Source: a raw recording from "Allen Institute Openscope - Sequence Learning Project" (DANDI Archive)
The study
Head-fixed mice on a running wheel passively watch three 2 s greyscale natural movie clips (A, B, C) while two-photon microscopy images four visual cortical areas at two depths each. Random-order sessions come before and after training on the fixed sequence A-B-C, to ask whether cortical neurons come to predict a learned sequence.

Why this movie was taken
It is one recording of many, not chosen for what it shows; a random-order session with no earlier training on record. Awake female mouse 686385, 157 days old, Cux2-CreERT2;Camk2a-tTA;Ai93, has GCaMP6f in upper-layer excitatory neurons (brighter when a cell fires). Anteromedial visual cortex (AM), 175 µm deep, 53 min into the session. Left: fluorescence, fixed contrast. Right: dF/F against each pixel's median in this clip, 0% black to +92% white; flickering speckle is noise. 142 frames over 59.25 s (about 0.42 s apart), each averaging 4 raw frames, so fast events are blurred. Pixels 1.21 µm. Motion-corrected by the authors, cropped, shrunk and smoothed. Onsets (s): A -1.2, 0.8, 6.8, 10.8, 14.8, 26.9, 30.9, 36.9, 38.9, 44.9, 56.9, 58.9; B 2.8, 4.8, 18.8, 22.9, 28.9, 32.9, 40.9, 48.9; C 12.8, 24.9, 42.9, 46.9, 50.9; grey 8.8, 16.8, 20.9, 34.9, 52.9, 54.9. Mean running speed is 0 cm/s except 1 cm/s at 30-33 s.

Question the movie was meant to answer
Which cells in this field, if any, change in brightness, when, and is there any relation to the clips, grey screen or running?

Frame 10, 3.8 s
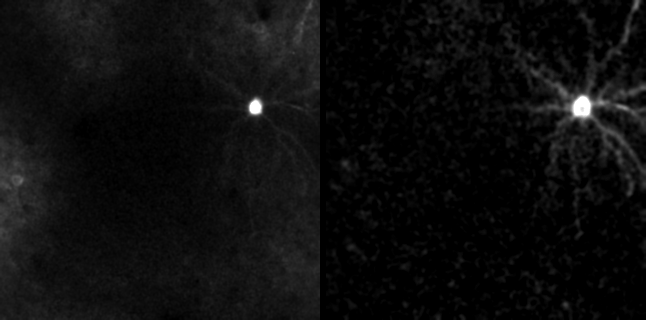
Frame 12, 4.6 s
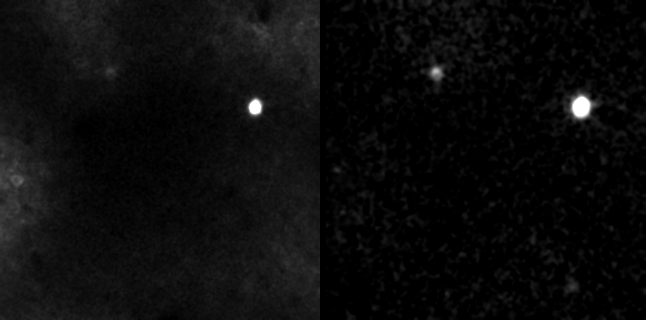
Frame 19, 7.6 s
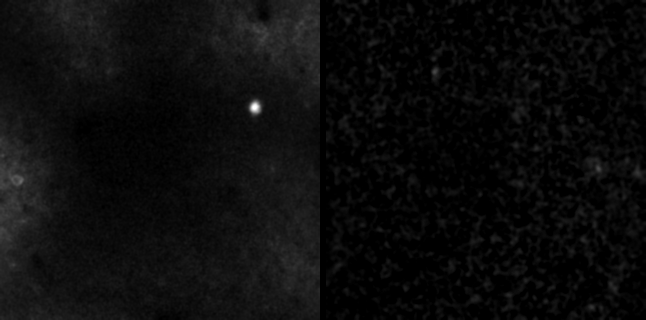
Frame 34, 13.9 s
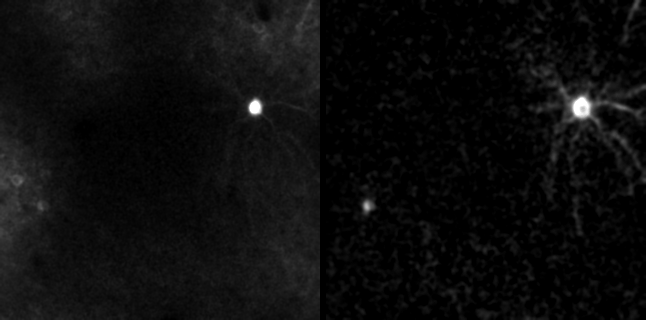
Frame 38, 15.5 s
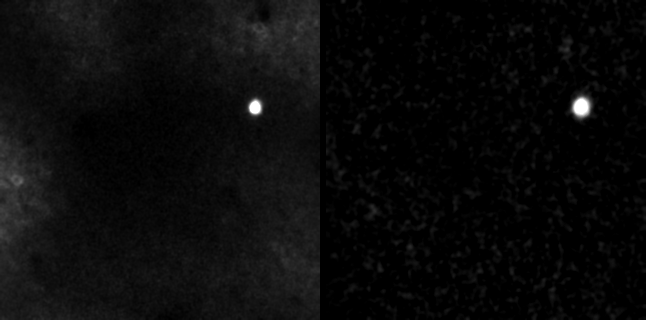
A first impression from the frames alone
Bursts may depend on stimulus history: they follow A-to-B or A-to-C switches and some grey-to-clip switches. The notes judged the nine bursts clip by clip and called them irregular. Sorting them by transition, using the listed onsets, looks less random. The cell bursts at 5 of 6 switches from A to B or C (2.8, 12.8, 32.9, 40.9 and 46.9 s; missed at 28.9 s) and at 3 of 5 grey-to-clip switches (18.8, 36.9 and 56.9 s). It bursts at only 1 of the 18 other onsets from 0.8 to 54.9 s (48.9 s, the burst shared with the group). Every burst start is labelled between about 0.2 s before and 0.9 s after an onset. The two labelled slightly early (48.7 and 56.7 s) could include post-onset raw frames if a label marks the start of its 0.42 s average. Inference: the cell may signal contrast with, or release from adaptation to, the preceding stimulus, which matters in a sequence study before training. The grouping was chosen after seeing the data. Recovery after a burst is a confound, because many of the other onsets come 2-4 s after one.

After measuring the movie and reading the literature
Neuron's apparent clip-history effect has simpler explanation
One very bright mouse visual-cortex neuron fired at 7 of 10 switches from clip A to clip B or C across two recordings, but a simpler rule (fires to B or C unless one of them was just shown) fits as well, so memory of clip A in particular is not shown.

The test that would decide this, a full-session fit of current clip, previous clip and time since last burst, cannot be run on one-minute excerpts; the nearest substitutes came out against an A-specific history effect.

Seen: one very bright AM neuron fires nine strong bursts in a minute, each lighting its dendrites. They fall at five of six A-to-B/C switches, three of five grey-to-clip switches and one of eighteen other onsets, as the reader counted. A small C-to-A transient (26.9 s) and a step 1.5 s into B (50.4 s) were left out, and locking to the two-second cycle is not significant.

The A-to-B/C contrast has p=0.0055 uncorrected but 0.26 after searching comparable rules. Among B/C onsets it is 5/6 after A against 2/7 otherwise (p=0.08), and vanishes when time since the last B/C clip is matched (p=0.50). After A against after grey is 5/6 against 1/2 (p=0.46). 'B or C, unless B or C was just shown' describes the data as well: 6/8 against 3/21.

A second recording, same mouse and field at 167 rather than 157 days, realigns on the same cell. A-to-B/C gives 2/2 against 1/13 while still (p=0.029; 0.057 if a small rise counts; 0.067 by circular shift), 2/4 against 1/25 overall. The simpler rule gives 3/5 against 0/10 (p=0.022). So some dependence on clip and recent clips has modest support in two of two minutes, but A's role is unresolved. Grey-to-clip fails to repeat (1/7), and an earlier burst probably fell in grey.

Other cells do not share the pattern; only the 48.7 s burst is shared. Could processing produce it? Motion and duplicate frames cannot. Four-frame averaging blurs onset by 0.42 s and the label convention is unknown: simulation lets the 56.7 s burst follow its switch if labels mark frame starts, but the second-session burst at 28.6 s would need a latency below 0.05 s, so it likely began at or before the switch. Excerpting limits the sample: only ten A-to-B/C switches exist, and the confound between A and recovery comes from the particular orders drawn.

Inference: a sparse B/C-preferring cell with recovery or adaptation, about 60%; intrinsic bursting about 20% (four event pairs exactly 6.30 s apart, p=0.06); A-specific history about 12%. Mechanism is untested. The claim covers one cell, one mouse. Nearest paper opened is PMC9981605, where adaptation and expectation shape V1 grating responses; sparse variable movie responses are known. What remains new is at most this single AM example. No source paper was found.

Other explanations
1. A specifically primes B/C. About 12%. For: second minute 2/2 vs 1/13; pooled still, within B/C, 7/8 after A vs 3/12, p=0.010. Against: rule-search p=0.26; p=0.12 after matching time since B/C; after-A vs after-grey p=0.12-0.46; 28.9 s miss.
2. Intrinsic or spontaneous bursting of an unusually bright cell. About 20%. For: phase locking not significant; four event pairs exactly 6.30 s apart, p=0.06 over all lags; one second-session burst is 70% risen (dendrite) in a frame labelled 28.57 s, which under the most favourable label convention needs a response latency below 0.05 s, so it likely began at or before the switch. The 56.73 s rise (46%) needs a latency of about 0.1 s or less if labels mark frame starts, and is pre-switch if they mark centres. Against: none of the 12 measured bursts is at a grey onset; B/C preference in both minutes.
3. Grey-to-clip contrast. Under 5%: 3/5 then 1/7.
4. Population or arousal drive. Not the general cause: eight of nine main bursts have 0-2 events in other cells, the ninth has eight. Cell silent in the running half of the second minute; pupil not available.
5. Motion or display artefact of the bursts: rejected.

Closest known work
Nearest opened: PMC9981605 (passages): V1 neurons to grating sequences, modelled by adaptation to the preceding stimulus plus expectation. Same: response depends on the previous item. Differs: V1, gratings, many cells, controls. Left as new: at most one AM cell, with natural clips, in two minutes.
PMC8397750 (passages): V1 responses to natural movies are sparse episodes, stable in timing and variable in strength across weeks. Differs: V1, clip order not the question in the passages read.
PMC7043888 (passages): natural image changes in a task, VIP focus.
PMC10849505, PMC12803279, PMC10860604: abstracts only; sequence, context or pattern-violation effects.

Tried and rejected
Saturated core trace replaced by rim and dendrites. Population counts contaminated by the cell's own dendrites, redone. Neuropil calibration of frame labels: too noisy. Rule search: best rule is B/C not after B (p=0.04 corrected, nine bursts); with 26.89 s the best rule changes (p=0.02), so the preferred rule is unstable. Simulation of 4-frame averaging: 56.73 s can be a post-switch response if labels mark frame starts; 28.57 s hardly can. CANNOT BE RUN HERE: full-session fit with interaction and time since burst, raw-rate timing, pupil, clip content.

